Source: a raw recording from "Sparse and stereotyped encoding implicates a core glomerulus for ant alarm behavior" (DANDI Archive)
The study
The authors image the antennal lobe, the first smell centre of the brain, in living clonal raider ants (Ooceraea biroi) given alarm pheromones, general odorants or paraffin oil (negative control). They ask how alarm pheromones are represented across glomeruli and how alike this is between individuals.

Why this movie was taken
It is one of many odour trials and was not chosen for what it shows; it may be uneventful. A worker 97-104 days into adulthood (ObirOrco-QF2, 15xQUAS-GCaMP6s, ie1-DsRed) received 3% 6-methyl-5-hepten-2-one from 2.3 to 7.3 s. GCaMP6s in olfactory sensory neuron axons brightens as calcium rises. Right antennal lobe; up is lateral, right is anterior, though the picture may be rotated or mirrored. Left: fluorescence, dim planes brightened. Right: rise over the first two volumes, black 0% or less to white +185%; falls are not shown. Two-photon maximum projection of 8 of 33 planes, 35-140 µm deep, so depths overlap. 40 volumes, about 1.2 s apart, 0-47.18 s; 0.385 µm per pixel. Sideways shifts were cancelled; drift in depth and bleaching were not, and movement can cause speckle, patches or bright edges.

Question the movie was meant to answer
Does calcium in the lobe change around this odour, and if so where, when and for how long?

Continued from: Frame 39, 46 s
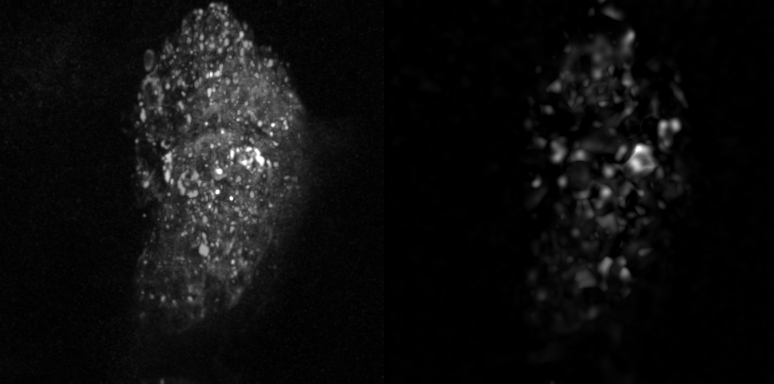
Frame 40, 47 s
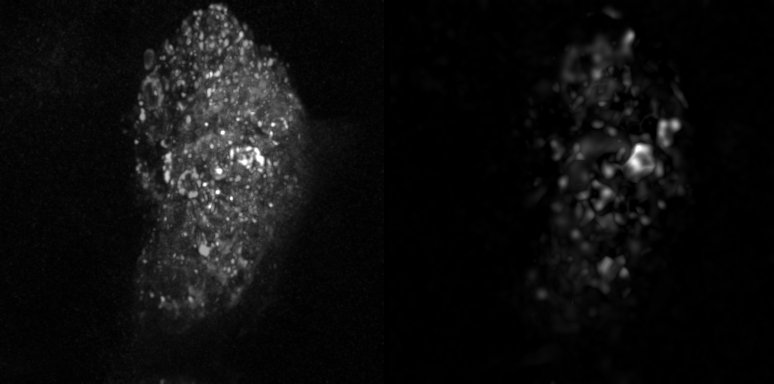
The antennal lobe probably moved a little further toward baseline depth in this last volume, almost 40 s after odour offset. The rise in the sensory axons falls again along the posterior edge and in scattered central spots, while the elongated bright body stays solid.

The anterior central glomerulus and the two-lobed cluster near the anterior margin keep nearly the same brightness and shape, as lasting calcium in their axons would predict. The broad band posterior to the anterior central patch becomes slightly clearer as its surroundings dim, but this change is small.

Overall, movement probably causes most of the widespread rise, because the same pattern recurred with matching anatomical changes long after the odour. The anterior central glomerulus is the best candidate for a response to the ketone: it brightened from about 11-12 s and stayed bright in both positions of the lobe until now. Without an odour-free trial of this ant, and with some depth drift, the link to the odour remains probable rather than certain.

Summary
Olfactory sensory neurons carry odour information from the antenna to glomeruli in the antennal lobe. Odorant opens receptor–Orco channels, the neurons fire, and calcium enters their axon terminals, where GCaMP6s reports it. Projection neurons and local interneurons receive this input, but their activity is not shown.

Two kinds of change overlap here. First, the lobe repeatedly shifted in depth. Patches spread across most of it at 2-4 s, sank at 5-6 s, returned at 7-8 s and nearly all vanished by 10 s as the medial ring reappeared. Similar widespread rises began near 12, 17, 23, 27, 34 and 40 s. Each came as anatomical structures broke up or changed outline, and each fell when they partly recovered. Later returns were less complete, so slow depth drift is likely too.

Second, three places brightened on their own schedule. An anterior central glomerulus began to brighten at 11-12 s and stayed bright to the end in both positions of the lobe. A small ring near the anterior margin appeared at 34 s, and a separate two-lobed cluster, about 20 µm more lateral, appeared at 42 s and lasted to 47 s.

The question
Calcium probably did rise in connection with the odour, in sensory axons of one anterior central glomerulus. The rise began at about 11-12 s, roughly four seconds after the nominal odour offset, and lasted through the remaining 35 s. It is not simply movement: compared with earlier volumes in which the lobe lay in a similar position, this place brightened far more than nearly all the rest of the lobe. The delay fits published practice in this preparation, where responses were typically not detected in the first five volumes and the peak was taken from the ninth to fourteenth (PMC11265976). A corresponding place brightened in a second trial of this ant with the same ketone, from about 14-16 s, and a ring-shaped glomerulus in the same region did so in another ant, but this place did not brighten in this ant's 4-methyl-3-heptanol trial. Depth drift may add to the rise, and no paraffin-oil trial of this ant was compared, so the link to the odour is probable rather than proven.

The lobe-wide pattern at 2-8 s is probably mostly movement, since it recurred long after the odour with the same anatomical changes. The round spot at 5-8 s is a weak candidate, because a displaced punctum explains it equally well. Weak responses elsewhere could be hidden by the movement, and inhibition cannot be judged because falls are not shown.

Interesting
1. The anterior central response starts late and barely fades in 35 s. Slow odour delivery, ketone lingering on the antenna or prolonged receptor firing could each contribute. I am moderately sure that this is calcium, but not why it lasts. Its ring shape fits sensory axons around a glomerulus's rim. Measuring odour arrival at the antenna, and comparing doses and oil trials in one ant, would help.

2. The lobe seems to alternate between two preferred positions, with eight onsets four to seven seconds apart. Irregular muscle contraction could do this; a steady haemolymph pump seems less likely. I am fairly sure of the movement but not its cause. Faster imaging with a calcium-independent marker, alongside video of the mouthparts and antennae, could test it.

3. The two-lobed cluster appeared about 35 s after odour offset. A cluster of the same shape and place also appeared late in this ant's 4-methyl-3-heptanol trial, so its axons probably have spontaneous bouts of activity. The small ring may do the same, in a glomerulus that responded to 4-methyl-3-heptanol in that trial. I am moderately sure of the first and less of the second. Long recordings without odour, before and after silencing the antennal nerve, would test this.

